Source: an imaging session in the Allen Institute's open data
# During an hour of 40 Hz flicker, visual cortex changes its active cells and drifts into slow waves

A lamp flashing forty times a second is meant to impose a fast rhythm on the brain. In the primary visual cortex of this mouse, the most conspicuous rhythm visible to calcium imaging was about forty times slower. As the hour went on, neurons at every imaged depth increasingly rose and fell together about once a second, much as cortex does on the way into sleep.

The flicker did reach the cortex. It excited some neurons and suppressed others. It also changed which neurons took part when the animal apparently stirred. When it stopped, the circuit did not return to where it had begun. A small set of previously unremarkable cells became active within a fifth of a second and, as a group, stayed active for the rest of the recording.

These are observations from one exposure in one mouse, with no steady-light or no-light session for comparison.

## The circuit and the experiment

Signals from the retina pass through the thalamus to layer 4 of primary visual cortex, and from there to layers 2 and 3. Layer 1, at the surface, holds a sparse population of inhibitory neurons. All these cells also receive inputs that report movement and arousal, so their activity depends on the animal's state as well as on the light. Flicker at 40 Hz is of interest as a proposed treatment for Alzheimer's disease, although its reported benefits in mice are disputed.

The mouse was a seven-month-old female, head-fixed on a disc. Excitatory and inhibitory neurons alike carried the calcium indicator jGCaMP8s, concentrated in their cell bodies, so the two classes cannot be told apart here. A two-photon microscope imaged eight planes, each 400 µm across and from 40 to 324 µm deep, 9.5 times a second. This account covers 2,395 neurons, with no sign that cells were counted twice across planes. Activity is given as a percentage of each cell's resting fluorescence.

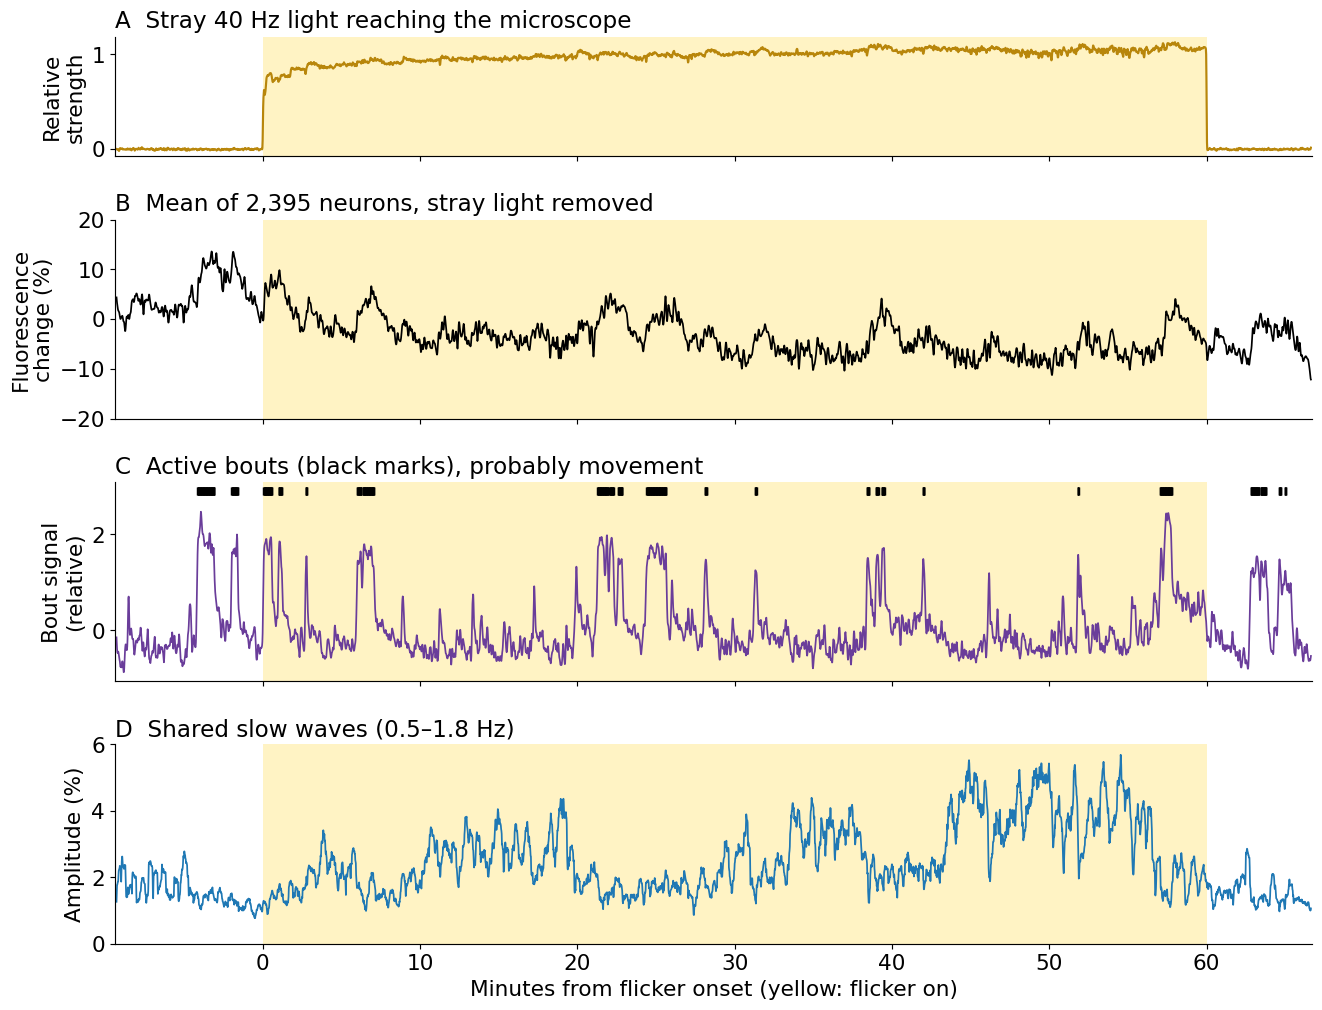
The stimulus log lists films throughout and no flicker, but the lamp left its own record as stray light in the microscope (panel A). It flashed at 39.998 Hz and was lit for half of each cycle. It started ten minutes into the recording and ran for sixty minutes, after which imaging continued for 6.6 minutes. The stray light was subtracted, and the main results also hold using only the instants between flashes.

The films left no detectable trace. Across twenty logged repeats of one film, all during the flicker, the average cell's activity correlated from repeat to repeat at 0.001, and the best cell did no better than the best in shuffled data. The screen was probably hidden or outshone. With the lamp off, the mouse may have been in darkness or may have seen the films.

No running or pupil measurements were available, but the cortex itself showed two clear states. Quiet periods were interrupted by 23 active bouts, lasting 5 to 77 seconds and filling 12% of the session (panel C). Two separate halves of the population gave nearly the same bout signal (correlation 0.94). Cells at the image border dimmed, as they do when the brain shifts, during 69% of bout time and 1% of quiet time. The bouts are therefore very likely movement, perhaps running.

## Cell bodies show no detectable 40 Hz rhythm

The microscope sampled each cell at a different point in the flash cycle on successive frames, so an hour of data can reveal a ripple much faster than the frame rate. Only one of the 2,395 neurons showed a 40 Hz ripple at a threshold that about two would pass by chance. An artificial ripple of 3% was detected in 86% of cells, so most real ripples must have been smaller than that.

This sets a limit on calcium and says little about spikes, because the indicator smooths away most of a 25-millisecond cycle. It is compatible with electrical recordings by Schneider and colleagues (Cell Reports, 2023). They found locking to 40 Hz flicker an order of magnitude weaker in visual cortex than in thalamus, strongest in fast-spiking inhibitory cells and very weak in excitatory cells of layers 2 and 3. They attributed this to the neurons' own filtering of fast inputs.

## Flicker redistributes activity without raising it

The population as a whole gave no sustained positive response (panel B above). Mean fluorescence dipped by 2% in the first two seconds, then rose briefly with a bout that began as the lamp came on. In quiet periods of the first six minutes it was about 5% lower than in the preceding six. It had been steady before and took the rest of the hour to lose about as much again, so bleaching of the indicator could explain the later decline but hardly the early one.

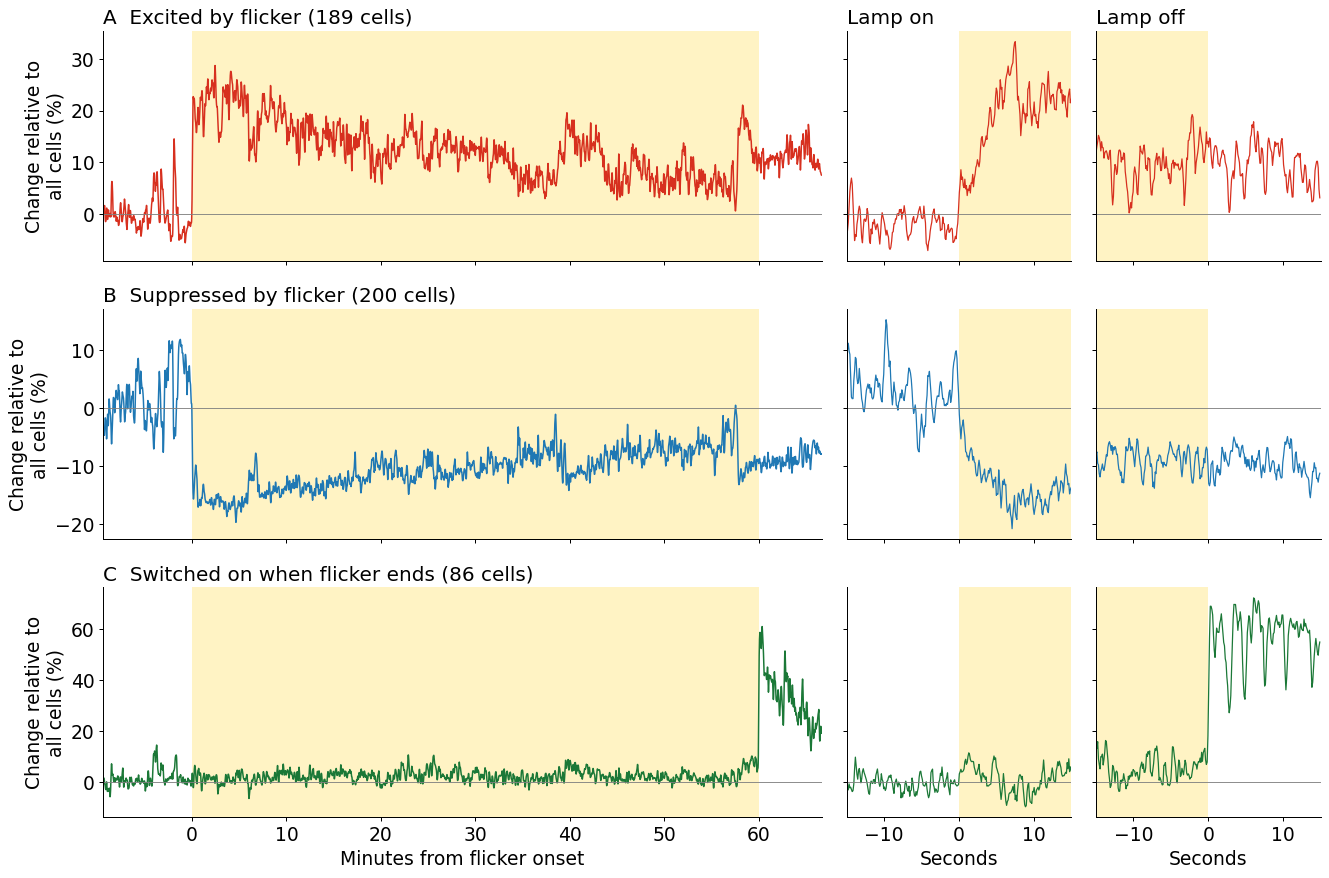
Individual neurons moved in opposite directions. Between quiet periods before and after onset, 189 cells (7.9%) rose by more than 15% relative to the population, and 200 (8.4%) fell by as much. The same comparison at arbitrary times during the flicker typically gave about 20 cells in each direction and never more than 86. With the population's own drop left in, such falls outnumbered rises about three to one. The very largest relative changes, over 30%, were mostly increases: 46 cells against 16.

Both groups began to change within the first second and took about five seconds more to develop fully, a time course the bout may have shaped (panels A and B). Seven to eleven minutes in, beyond the period used to identify them, the excited cells stood at +19% and the suppressed cells at −14%. These and the group levels in the next two sections are relative to the population. The groups' rapid calcium fluctuations had doubled and halved, respectively, which points to a change in firing and not merely in resting brightness.

The two groups were intermingled across the field, and both were commoner at depth. At 242–324 µm, 11% of neurons were excited and 13% suppressed. At 81–162 µm the figures were 5% and 4%. The difference remained among cells of similar brightness, but deep cells also shifted about three times as often at arbitrary times, so it may not be specific to the lamp.

The deeper planes lie in or near the layer that receives most thalamic input. A plausible reading is that the lamp drives some thalamic channels and silences others, while local inhibition keeps total activity from rising. These cells could be responding to the added light, or to its washing out the films, rather than to its flickering.

## The response fades, but excitation returns after long bouts

Both effects weakened over the hour. In the long quiet stretch between about 43 and 57 minutes, the excited cells stood at only +8% and the suppressed cells at about −8%. This looks like ordinary adaptation.

A bout at 57 minutes, however, restored most of the excitation. In the 100 seconds after it, the excited cells stood at +17%, compared with +21% after a bout early in the hour. A similar revival followed the bouts near 39 minutes, but not brief bouts or those with the lamp off. The suppressed cells slipped to −11%, but only because other cells brightened more. Their own fluorescence did not fall.

Both groups therefore kept the direction of their response for the whole hour, while the size of the excitation varied with the animal's recent state. Much of its apparent adaptation may reflect falling arousal, acting either within the brain or through the pupil and eyelid. A fading lamp is an unlikely cause, since the stray light grew stronger over the hour.

## The end of flicker recruits different cells

If the lamp simply added an input, switching it off should undo what switching it on had done. It largely did not. Across neurons, the change at offset correlated with the change at onset at only −0.11, where a full return to baseline would have given about −0.5. Seventy cells did drop by more than 20% when the lamp went out, about a third of them from the excited group, but that group still averaged about +10%. The suppressed group showed no rebound and stayed at −9%.

Meanwhile, 86 neurons (3.6%) rose by more than 20% (panel C above). As a group they had stayed within about 2% of baseline through most of the flicker. They jumped within 0.2 seconds of the last flash and averaged 56% above baseline over the first 15 seconds, a period not used to pick them. They were still 33% up after two minutes and 20% up when the recording ended. Only 11 belonged to the suppressed group, against seven expected by chance.

Changes of state can shift this many cells, so the count alone proves little. The evidence lies in the timing: the cells jumped as the lamp went out, no bout occurred then, and the tissue around them dimmed slightly as they brightened.

These cells had not behaved this way before the flicker, when the lamp was also off. Their activity therefore reflects the preceding light, though a shorter exposure might have sufficed. My guess is that it starts in the retina, which takes many minutes to recover from bright light and could supply a lasting signal of darkening, akin to an afterimage. Recovery from adaptation within the cortex is also possible. Slow changes in resting fluorescence could contribute to the lingering offsets of the other two groups, but could not produce this abrupt step.

## The light changes which neurons join a bout

Bouts raised mean fluorescence by 4–7%, and a minority of cells rose far more. Neurons whose rise exceeded one standard deviation of their own activity made up 13% of the population before flicker and 8% during and after it. With bout times shuffled, fewer than 0.5% qualified. The flicker changed who these neurons were.

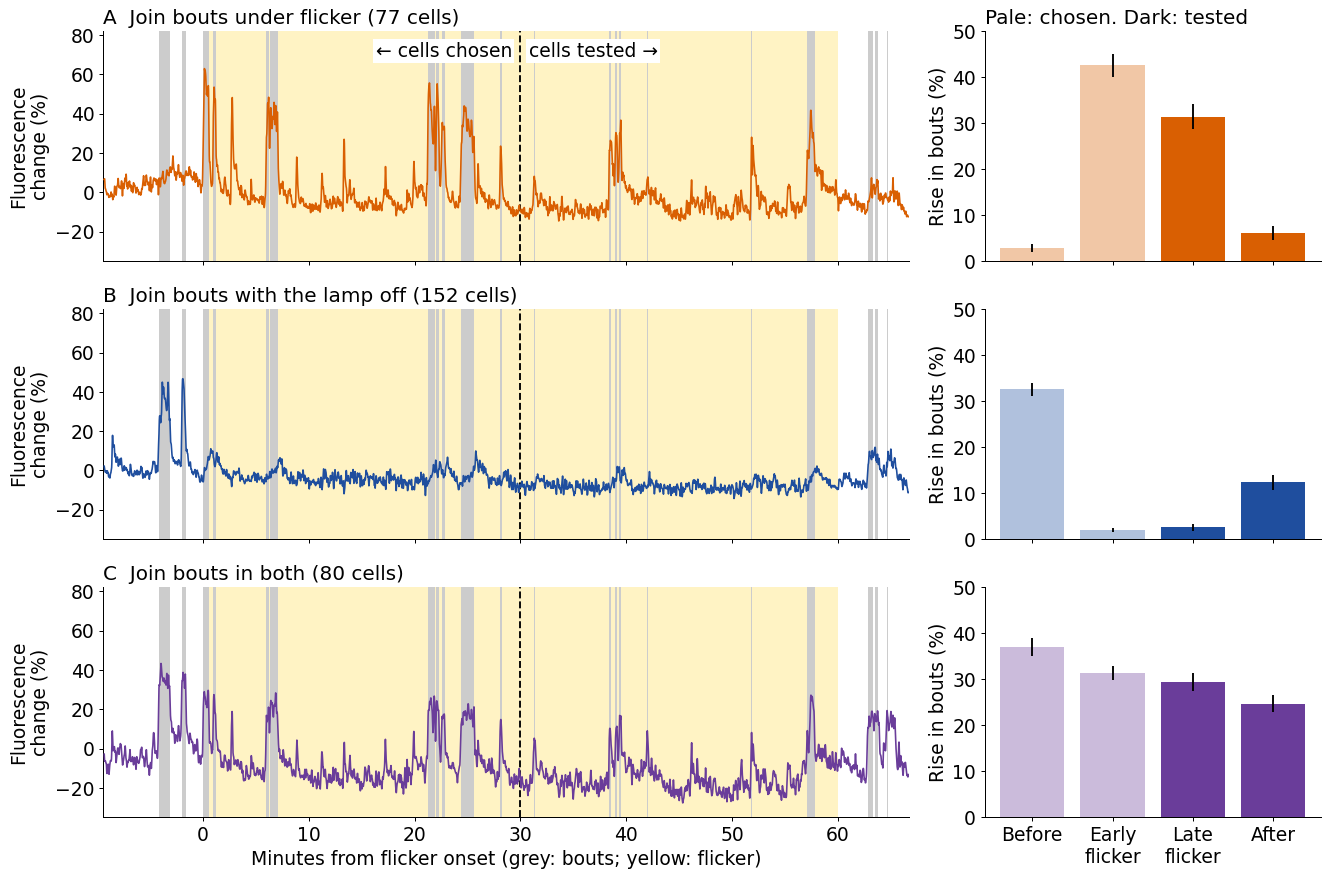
Three groups were identified from the baseline and the first half hour of flicker, then followed through the rest of the session. Seventy-seven cells joined bouts only under flicker (panel A). They rose by 31% in later flicker bouts but by just 6% in bouts after the lamp went off. In quiet periods the flicker had left them almost unchanged, so they needed the light and the active state together.

Another 152 cells joined bouts before the flicker and dropped out during it (panel B). They rose by 3% in late flicker bouts and by 12% once the lamp was off. That recovery was partial, since their original rise had been 33%. A third group of 80 cells joined bouts in both conditions, rising by 29% in late flicker and 25% afterwards (panel C). Their steadiness suggests that the bouts were broadly the same kind of event throughout.

Gradual drift does not explain the switch. The population pattern in the first flicker bouts resembled that of a bout 57 minutes later (correlation 0.60) more than that of lamp-off bouts a few minutes earlier (0.34). Bouts before and after the flicker, over an hour apart, correlated at 0.53. When bouts were timed from tissue movement alone, the switch at onset remained, though the return afterwards was less clear. Only six bouts occurred with the lamp off.

Under flicker, bouts also suppressed cells consistently. Of 95 neurons that fell during early flicker bouts, 95% fell again in later ones, by 12% on average, against 43% of all neurons. Only about half of them had fallen in bouts before the flicker.

At 324 µm, 24% of cells joined bouts in at least one condition, compared with 12% at 81–283 µm. The fifty or so cells at 40 µm, presumably mostly layer 1 inhibitory neurons, also tended to join more often, but were too few to be sure.

Pakan and colleagues (eLife, 2016) showed that the effect of running depends on visual context. Somatostatin-expressing inhibitory cells and excitatory cells responded to running mainly during visual stimulation, whereas most VIP and parvalbumin inhibitory cells responded in darkness too. The flicker-only and both-condition groups here could correspond to those classes. The lamp-off group is less expected, because it suggests light removing a state response. One possibility is that inhibitory cells recruited by light and movement together hold it down. Another is that movement changes what the eye sees differently in the two conditions.

## Slow waves build up under the lamp

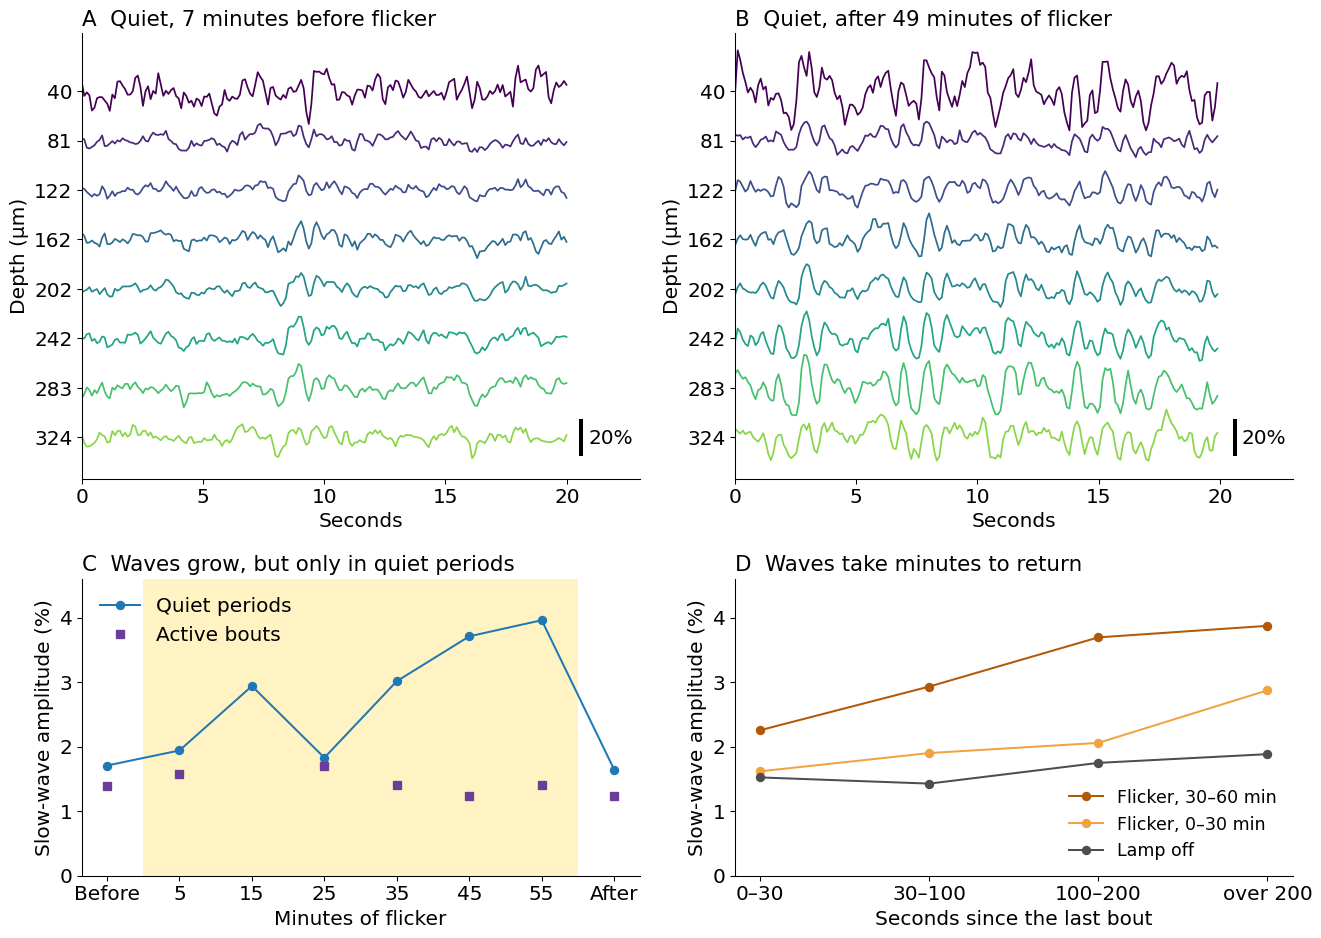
Before the flicker, quiet cortex showed modest shared fluctuations (panel A). Late in the hour these had become irregular trains of large waves (panel B). Between 44 and 56 minutes, population activity dipped at a typical interval of 0.95 seconds, with half the intervals between 0.6 and 1.4 seconds. Each dip lasted about 0.4 seconds and was about 12% deep.

The root-mean-square amplitude of shared activity between 0.5 and 1.8 Hz rose from 1.7% in baseline quiet to 4.0% in quiet periods of the last ten minutes of flicker (panel C). The average correlation between pairs of neurons in that band rose fourfold, from 0.009 to 0.038. These values are small partly because single-cell signals are noisy. In the late stretch, 77% of neurons followed the waves in the other planes with a correlation above 0.1, compared with 45% at baseline. Only 0.2% moved against them.

All eight depths rose and fell within about 40 milliseconds of one another, including the presumed inhibitory cells of layer 1. The waves roughly doubled below 200 µm and grew about 1.5-fold above. That boundary also separates the microscope's two beams, so depth differences are tentative.

The waves were just as large in the instants between flashes, and they survived full subtraction of the surrounding tissue's signal. They did not follow tissue movement at the image border. A heartbeat sampled too slowly could mimic such a rhythm, but it would appear out of step in planes scanned at different moments, and these waves were in step.

Near-simultaneous dips across layers, with inhibitory cells apparently joining in, suggest that the network briefly loses its shared excitatory drive. This is what happens in the down states of drowsiness and slow-wave sleep. Head-fixed mice are known to fall asleep often during imaging (Turner and colleagues, eLife, 2020). Without brain-wave, muscle or eye measurements, sleep remains an interpretation here.

## Long bouts hold the waves off for minutes

The waves did not grow steadily. During bouts their amplitude stayed between 1.2% and 1.7% throughout the session. Between 20 and 30 minutes, when bouts were frequent, even the quiet periods fell back to 1.8%.

In the second half hour, wave amplitude averaged 2.3% in the first 30 seconds after a bout, 2.9% at 30–100 seconds and 3.9% beyond 200 seconds (panel D). Long or clustered bouts kept the waves low for about three minutes, whereas after a brief one at 52 minutes they were back within a minute. Longer rests do not fully explain the growth across the hour, though there were only a few to compare. More than 200 seconds after a bout, amplitude was 1.9% with the lamp off, 2.9% in the first half hour of flicker and 3.9% in the second.

Two processes may be at work. One pushes the cortex toward synchrony over tens of minutes. The other is triggered by sustained movement and holds synchrony off, perhaps through acetylcholine or noradrenaline. The second may also be what revives the excited cells.

Whether flicker causes the slow push is open. Zhou and colleagues (Cell Research, 2024) reported that 40 Hz flicker raises adenosine in mouse visual cortex and promotes sleep, which offers a mechanism. But their extra sleep came after the flicker, and slow activity in the waking brain was unchanged during it. Here the large waves ended with the bout at 57 minutes, while the lamp was still on, and amplitude was 1.6% in the few minutes recorded after the flicker. A mouse resting for an hour under any light might do the same.

Whatever the cause, this cortex was in very different states at different times under the same lamp. Which neurons were active, how strongly the light excited them and how closely they moved together all varied with that state.

